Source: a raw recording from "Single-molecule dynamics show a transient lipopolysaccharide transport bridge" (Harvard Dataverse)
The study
The authors label one subunit (LptA, B, C, D or E) of the machine that carries LPS from the inner to the outer membrane, and film single molecules in bacteria (inferred to be live Escherichia coli) by TIRF, which lights only the side of each cell next to the coverslip.

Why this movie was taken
It is one of several recordings of cells carrying an arabinose-inducible LptC-LptA fusion, with and without arabinose. This is an uninduced control. Grey spots are labelled LptB, the cytoplasmic ATPase of the inner-membrane complex (identity inferred from strain numbers; tag and dye unknown). Cell outlines are not shown and no stimulus is recorded. 150 frames, 0.50 s apart (0 to 74.8 s), are the start of a 200 s recording. The field is a spot-rich 30.7 µm square, 0.080 µm per pixel after 2x enlargement, lightly smoothed, background-subtracted, with fixed contrast and no bleach or drift correction. Brightness and spot counts cannot be compared between movies. Spots can vanish by bleaching, blinking or leaving the lit zone; some may be dye stuck to the glass.

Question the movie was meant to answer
Without induction of the fusion, how do single LptB spots behave over time, and how long does each stay visible?

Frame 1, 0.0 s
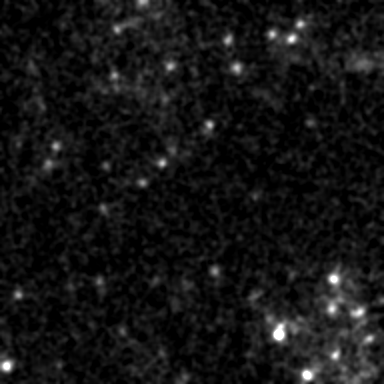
LptB is the motor of the LPS export machine. From other work, two LptB subunits sit on the cytoplasmic face of the inner membrane beneath LptF and LptG, and their ATP hydrolysis lifts LPS out of that membrane and onto LptC. LptA then links LptC across the periplasm to LptD-LptE, which inserts LPS into the outer membrane. LptB never touches the outer membrane, so its motion can report on the assembly it belongs to: a complex bridged to the slow-moving outer-membrane translocon should stay put, whereas an unbridged one should diffuse in the inner membrane. The movie asks how long LptB spots persist and hold position when the LptC-LptA fusion is not induced.

At the start, about two dozen compact spots are resolved well enough to follow, which suggests that these labelled molecules moved little during the exposure. A few are much brighter and probably hold several labels, since each complex carries two LptB copies and neighbours can overlap. Hazy patches and short streaks, strongest around the bright group, could be moving or out-of-focus LptB, or cell autofluorescence. One frame cannot separate bridged complexes from dye stuck to glass, nor give any lifetime.

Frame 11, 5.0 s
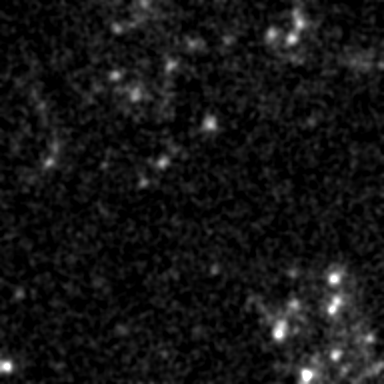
LptB is showing two behaviours. One set is held in place: the brightest molecules or clusters, and several dimmer ones such as the row in the middle of the field, keep their positions through the 5 s. Free diffusion in the inner membrane should have carried them off, so these are probably motors in complexes bridged to the outer membrane, although dye on glass would look the same.

The other set is restless. Around the bright group, short-lived spots and smears rearrange between frames, which favours mobile LptB over steady autofluorescence for part of the haze noted earlier. A signal beside one stationary spot strengthens, fades by 4.0 s and returns by 5.0 s, consistent with passing molecules or blinking.

Lifetimes already differ. One upper spot loses most of its signal within 1 s, while another low in the field is bright from 2.5 to 4.0 s, then gone. Such losses could be bleaching, blinking or release into diffusion.

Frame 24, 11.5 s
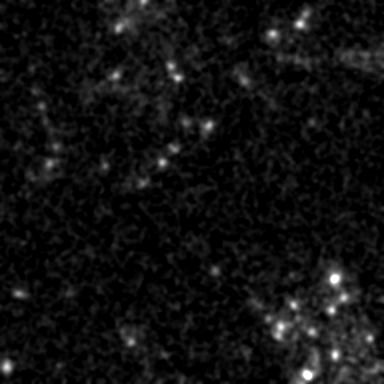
Much of the LptB stays anchored while a mobile pool moves around it. The brightest spots and the middle row have now held position for 11.5 s, far longer than free membrane diffusion should allow. This favours bridged complexes, though dye on glass is still not excluded.

In the bright group, the signal beside one stationary spot comes and goes: it is absent at 6.0 and 7.0 s, merges with that spot by 8.0 s and lies about 1.3 µm away at 11.5 s. Because it hovers around the same places, confined motion or several blinking molecules fit better than one complex drifting past. A second spot in the group appears at 5.0 s and then keeps its place, as captured LptB or recovering dye would.

In the topmost trio, one spot keeps full brightness to 7.5 s and is gone at 8.0 s, still absent at 11.5 s, so bleaching or release is likelier than a short blink. Elsewhere in the upper field, a spot appears at 11.0 s beside a fixed one. The lower bright cluster dims at 8.0 s and shows as two neighbouring sites about 0.7 µm apart, supporting several labels there.

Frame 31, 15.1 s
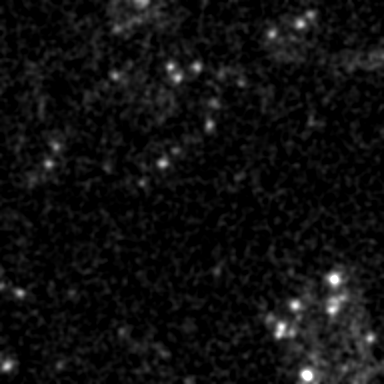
Most anchored LptB stays put while neighbouring labels come and go. The brightest spots have now held position for 15 s, as bridged complexes or dye on glass would.

In the bright group, one fixed spot between the lower cluster and the right-hand neighbours keeps its brightness to 13.6 s and is lost within one 0.5 s interval, gone from 14.1 s. Such a sudden loss is what bleaching of a single label, or release into fast diffusion, would produce. Its neighbours are briefer: one flashes only at 14.6 s, and another is seen at 14.1 s and fades by 15.1 s, as passing LptB or blinking would.

Elsewhere, LptB sites are being gained. In the upper field, a third spot joins a stationary pair at 12.6 s, making a second trio, and keeps its place to 15.1 s. It lies about 8 µm from the spot lost earlier from the topmost trio, so it is a separate site. Beside a survivor of that topmost trio, a dimmer spot is present at 11.0 to 12.1 s, absent at 12.6 s, and back at the same place from 14.1 s. Capture of mobile LptB or dye recovery would explain either arrival.

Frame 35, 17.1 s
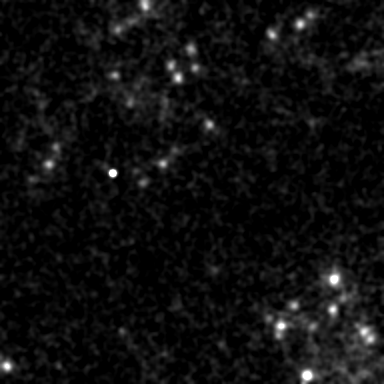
Anchored LptB holds its place while a more mobile pool shows itself beside it. In the bright group, a compact spot between the fixed ones at 15.6 s smears at 16.1 s, sharpens about 0.7 µm away at 16.6 s, then lies dimmer about 1.1 µm from there at 17.1 s. If it is one molecule, it is probably an unbridged inner-membrane complex diffusing past stationary ones; several blinking molecules could look similar. The hovering signal in this group brightens until 16.1 s, then fades, while its fixed neighbour persists.

Lifetimes still vary. A stationary spot at the left edge, away from any diffuse cell signal, is lost by 16.6 s; dye on glass is a likely identity, with bleaching or blinking the likely cause. The third spot of the newer upper trio has stayed about 4.5 s, longer than a passing molecule should. At 17.1 s new spots appear above that trio and beside the far-right fixed spot; capture and dye recovery remain possible. The isolated, very sharp flash left of the middle row is probably a camera hit, not LptB.

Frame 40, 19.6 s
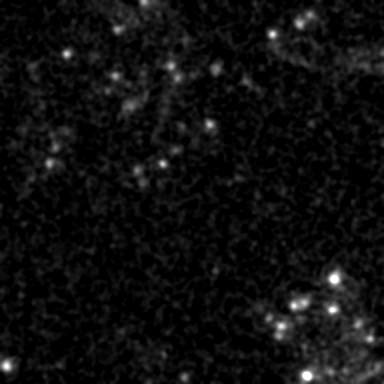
Mobile LptB keeps arriving beside anchored molecules, and while most arrivals move on, one appears to settle. Next to the fixed spot at the end of the middle row, a weak signal brightens about 1.2 µm away and by 18.6 to 19.6 s keeps its place, as captured LptB or recovering dye would. By contrast, the spot above the newer upper trio is gone after one frame. That trio's third member lasts until 18.1 s and is absent from 18.6 s, giving a visible life of about 5.5 s; unbinding or bleaching would both end it, while its two neighbours persist.

In the bright group, the mobile spot pauses and brightens at 17.6 s, then disappears. Other signals flash at 18.1 s below the cluster and beside the bright lower spot, as passing or blinking molecules would. Beside the far-right fixed spot, the newcomer smears at 17.6 s, and a dimmer signal then holds about 0.7 µm away through 19.6 s. If this is one molecule, it may have moved and become confined.

The brightest anchors still hold position at 19.6 s. In the upper left, a signal brightens at 17.6 and 19.1 s at nearly the same place, which favours blinking or local motion over permanent loss.

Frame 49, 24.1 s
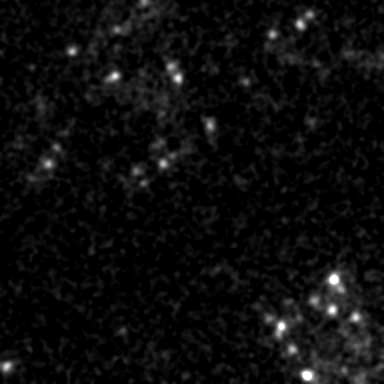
LptB anchoring now looks stable at some sites but finite at others. The two brightest spots on the edges of the bright group still hold position at 24.1 s. Within it, one stationary spot that had stayed put for about 18 s keeps its place to 22.6 s, dims at 23.1 s and is absent at 24.1 s. A new spot about 1.6 µm away overlaps with it at 23.1 s, so this is not simply one molecule hopping. The loss could be release or bleaching; the arrival could be capture of mobile LptB or dye recovery.

Not every dimming is an ending. The lower cluster brightens to 22.6 s, breaks into weaker spots at 23.1 s and is bright again at 24.1 s, as blinking or local motion would produce. The left-edge spot lost earlier is back at the same site from 20.6 to 21.6 s, so blinking dye or renewed binding fits better than permanent bleaching. On the group's right side, one signal vanishes by 21.1 s and returns nearby at 22.6 s, while its fixed neighbour, steady since the start, is lost by 23.1 s.

A weak companion about 1.1 µm from the uppermost anchor recurs from 20.1 to 24.1 s, suggesting a confined molecule more than passing traffic.

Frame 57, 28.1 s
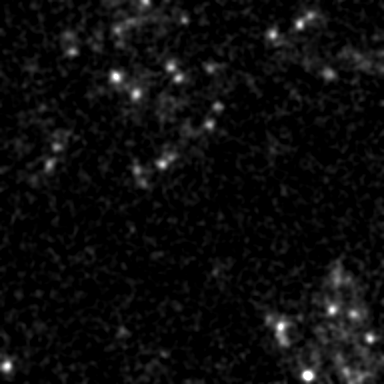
LptB at even the brightest anchors can be lost from view. The uppermost anchor of the bright group held its place at nearly constant brightness for 27 s, was weaker at 27.6 s and left only diffuse signal at 28.1 s. It was brighter than typical single spots, so several labels were probably lost within about 1 s. Departure of a whole assembly would fit, but one intermediate frame cannot exclude quick successive bleaching, and the diffuse signal left there could be mobile LptB. The bright lower-edge anchor persists.

On the group's right side, a dim spot appears 1 to 2 µm from the existing one at 25.6 s and brightens as that neighbour fades. Their overlap, and the first site's recovery by 27.6 s, argue against one molecule hopping. The newer spot shifts by several tenths of a micrometre, probably confined rather than rigidly held.

Other LptB sites are gained. In the middle of the field, a spot joins a fixed one by 26.6 s and keeps its place to 28.1 s, and a second newcomer in the upper field is fixed from 27.1 s. Both are consistent with capture of mobile LptB or dye recovery.

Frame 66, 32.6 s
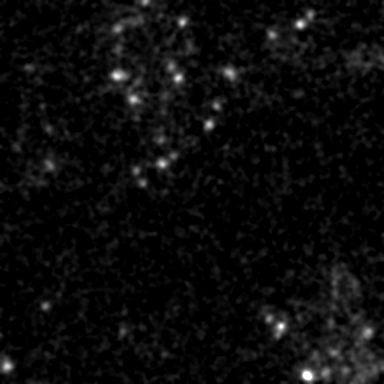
In the bright group, three labelled LptB sites drop out together, but they were not behaving alike beforehand. A fixed spot visible since the start, for about 32 s, goes from near full brightness to nothing between 32.1 and 32.6 s. A new spot, first weak at 29.1 s about 2 µm from it, wanders by several tenths of a micrometre and so looks confined rather than anchored. The third, about 1.7 µm away on the other side, had already shifted and dimmed at 32.1 s. The diffuse signal around them does not fall abruptly and the lower cluster and lower-edge anchor remain, so a shift of the cell out of the lit zone is not supported. Separate bleaching, release or movement that happened to coincide is possible; no shared cause is shown.

Elsewhere, a fixed spot at the left fades and is also lost at 32.6 s. A bright upper-left spot dims, then recovers by 31.1 s near the same place, favouring blinking, local motion or an overlapping molecule over bleaching. The middle row stays anchored. Right of the upper pair, a faint smear at 32.1 s sharpens by 32.6 s, possibly mobile LptB slowing.

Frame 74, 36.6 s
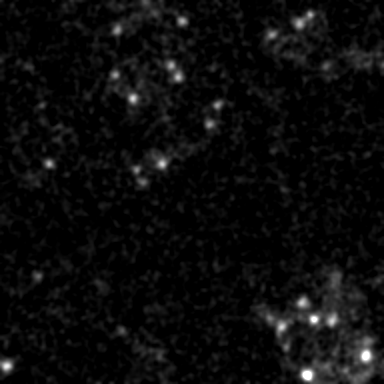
LptB signals reappear in the bright group, but mostly at new places, while its lower-edge anchor and lower cluster hold position. The gap stays mostly empty until 34.6 to 35.1 s, when weak signals appear. A compact spot forms above the gap at 36.1 s and remains at 36.6 s, when two more appear below it, about 1.5 µm apart. The nearest of these lies about 1 µm from the fixed site lost at 32.6 s, so this is not the old set of spots returning to view. Arrival of mobile LptB or dye recovery fits better, and one or two frames cannot show anchoring. On the right, the former far-right site lights again at 35.6 s, and a bright spot about 1.3 µm from it appears at 36.1 s and strengthens at 36.6 s. A flash beside the lower cluster, seen only at 36.1 s, looks more like passage or blinking.

In the upper left, a bright elongated signal resolves by 33.1 s into two sources about 0.9 µm apart; one is lost by 34.1 s and the other persists, so overlapping molecules probably contributed to the earlier brightness changes. The possible slowing molecule right of the upper pair is gone by 33.1 s, so it did not settle.

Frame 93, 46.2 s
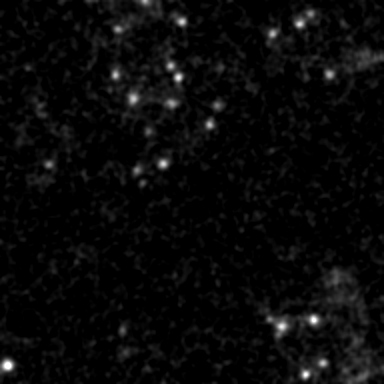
One of the new LptB molecules in the bright group is now clearly anchored: the central spot appears at full brightness at 36.6 s and keeps its place to 46.2 s, far too long for free membrane diffusion. Its companions behave differently. The spot above it shifts and fades by 38.2 s, then is gone by 39.7 s. The one beside it creeps about 1.3 µm by 42.2 s, flickering on the way, and is lost by 43.2 s; if it is a single molecule, it is probably an unbridged or loosely held complex moving slowly in the inner membrane.

The lower-edge anchor drops to about half its earlier brightness at 40.2 s and holds that level in place, as losing one of two similar sets of labels would do. About 1.8 µm away, a neighbour returns to nearly the same site, absent at 44.7 s but back at 46.2 s, favouring blinking or confined motion. The bright right-side spot holds for about 2.5 s, fades at 38.7 s and is gone by 39.2 s.

In the upper left, a close pair holds throughout while faint signals shift below it, probably mobile LptB; the middle row remains fixed.

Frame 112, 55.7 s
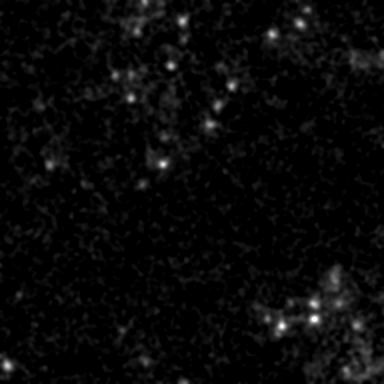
LptB at the bright group's lower-edge site ends a visible life of about 50 s: it holds its reduced level to 50.2 s, then is absent from 50.7 s. Coming about 10 s after it lost half its signal, and nearly as large, this second drop fits two labels or two similar sets of labels bleaching one after the other, though stepwise release is possible. Its neighbour brightens at 51.2 s, shifts by several tenths of a micrometre and is gone by 55.7 s, as mobile or confined LptB would behave. The central anchor has now held for about 19 s.

Above that anchor, signals brighten at 51.2 s, smear at 52.7 s, weaken, then form a compact spot about 1.2 µm away at 55.7 s, suggesting several mobile or blinking molecules. A flare farther up at 49.2 s soon fades.

Late-arriving sites can be lost too. In the upper left, one of the close pair stays to 47.7 s, ending about 37 s in place, and shows again only briefly at 50.7 to 51.2 s while its partner stays. The newcomer at the end of the middle row ends after about 34 s, at 52.7 s. Farther right, beside the fixed middle spots, another appears at 50.7 s and keeps its place to 55.7 s, consistent with capture or dye recovery. An isolated, very bright spot lying away from diffuse cell signal has been just as still; it is probably dye on glass, so stillness alone does not prove bridging.

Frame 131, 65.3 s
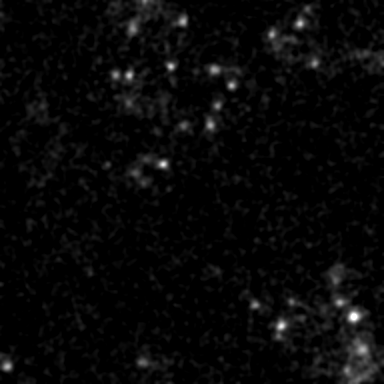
LptB at the central site of the bright group has reached the end of a visible life of about 21 s. It dims in place at 57.2 s and is absent from 58.7 s, as stepwise bleaching of its labels would produce, though release is possible. The spot above it is already gone by 57.2 s, so that one did not settle.

The lower cluster keeps its place throughout and brightens only at 58.7 to 60.2 s, suggesting blinking or a brief overlapping visitor. Its left neighbour holds to 62.2 s and is lost by 63.8 s; a spot 1.5 µm away at 65.3 s could be the same molecule, freed, or another. On the right, one dim site recurs at nearly the same position, favouring a blinking, held LptB over passing traffic. Beside it, bright signals at 58.7 and 65.3 s lie about 0.7 µm apart, with little between, so their identity is unclear.

Beside a fixed middle spot, a newcomer stays from 57.2 to 58.7 s and is gone by 60.2 s. The nearby row of three persists, while two stationary spots farther left are lost by 62.2 s.

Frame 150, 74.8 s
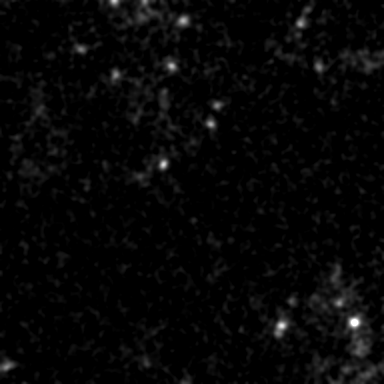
Some LptB remains anchored to the end, while losses at other sites prove reversible. In the bright group, the right-hand signal dims by 68.3 s, flickers, is absent at 70.3 s, and is bright again from 73.8 to 74.8 s about 0.5 µm away. A blinking, confined molecule or a fresh arrival would fit; irreversible bleaching of one molecule would not explain the return. The dim site beside it persists throughout, strengthening the case that it is held. The lower cluster resolves clearly at 70.3 s into its two sources about 0.7 µm apart. A spot between these sites, bright only at 73.3 s, is probably a visitor or blink.

Elsewhere, a brief neighbour of the fixed upper-left spot is gone by 66.8 s, while that spot and the surviving member of the close pair both last to the end. One of the topmost spots, fixed since the start, is lost suddenly after 69.3 s, and the outer member of the middle row of three is gone by 68.3 s after about 17 s; its neighbours hold. The left-edge site, lost at 16 s and seen again since, is occupied once more from 68.8 to 73.3 s. It lies away from diffuse cell signal, so blinking or rebinding dye on glass is likelier than captured LptB. Visible lifetimes thus range from under a second or two to tens of seconds, but do not directly measure bridge lifetimes.

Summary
LptB powers LPS export from the cytoplasmic face of the inner membrane. From other work, LptA bridges this complex to the outer membrane, so bridged motors should stay put and unbridged ones diffuse; linking the inner-membrane protein TolA to outer-membrane proteins immobilises it in this way (PMC5852019). Here LptB showed both behaviours without induction of the fusion. Several sites, including two in the middle row, three in the upper field and the lower cluster, are occupied from start to end, most keeping position to about 50 nm. Around them, smears and short-lived spots rearranged over diffuse bands, probably a mobile pool. Some anchored sites were lost: the uppermost anchor by 28.1 s, the lower-edge anchor by 50.7 s in two similar steps, and a central site visible from 36.6 to 57.7 s. Three neighbouring sites vanished together at 32.6 s, but the diffuse signal around them did not drop, so no shift of that cell is shown. Other sites gained spots that stayed, and some recovered after disappearing, so losses did not always end occupancy. Diffuse cell signal and spot number both fall, as expected if bleaching contributes.

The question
Partly answered. Single LptB spots fall into two broad groups: fixed ones and brief or shifting ones. Of 29 sites steadily occupied in the first 5 s, about half had ended their first run of visibility by about 32 s and six lasted to 74.8 s. Automated linking gave about 630 tracks, roughly half seen in one frame only (inflated by noise and broken tracks), 89 lasting 5 s or more and 31 lasting 20 s or more. Sites occupied at both 0 and 74.8 s give only minimum durations, and replacement cannot be excluded. Bleaching, blinking and focus prevent reading these as bridge lifetimes. Some fixed spots lie away from any diffuse cell signal and are probably dye on glass. Stillness is also imperfect evidence for bridging: TonB, an inner-membrane protein, is confined to about 0.27 µm even without its ligand (PMC5147803). One other uninduced field and one induced field also contain both fixed and brief spots, but these fields cannot show what the fusion changes.

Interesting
1. Late arrivals can stay. Beside a fixed middle spot, one holds from 26.6 to 74.8 s; others hold from 27.1 s to the end, from 11.0 to 47.7 s, from 18.6 to 52.2 s and from 14.1 to 46.7 s. This could be capture of a mobile complex forming a bridge. Confidence is low to moderate, since dye recovery or sticking also fits. Test: track LptB and LptD in two colours, and repeat with LptA depleted.

2. Some LptB appears confined, hovering, creeping or recurring within about 1 µm (bright group's right side, 20 to 75 s). It might be tethered loosely or probing nearby translocons. Confidence is low; blinking neighbours look similar. Test: faster tracking with a photostable dye and cell outlines.

3. Bright anchors end differently. The lower-edge one loses about half its signal at 40.2 s and the rest at 50.7 s, suggesting two labels or sets of labels, perhaps two LptB in one complex or neighbouring complexes. The uppermost loses all its signal within about 1 s near 27.6 s, which could be departure of a whole assembly or rapid bleaching. Confidence is moderate for multiple labels, low for their number. Test: count bleaching steps against monomer and dimer standards, and vary laser power to separate bleaching from release.

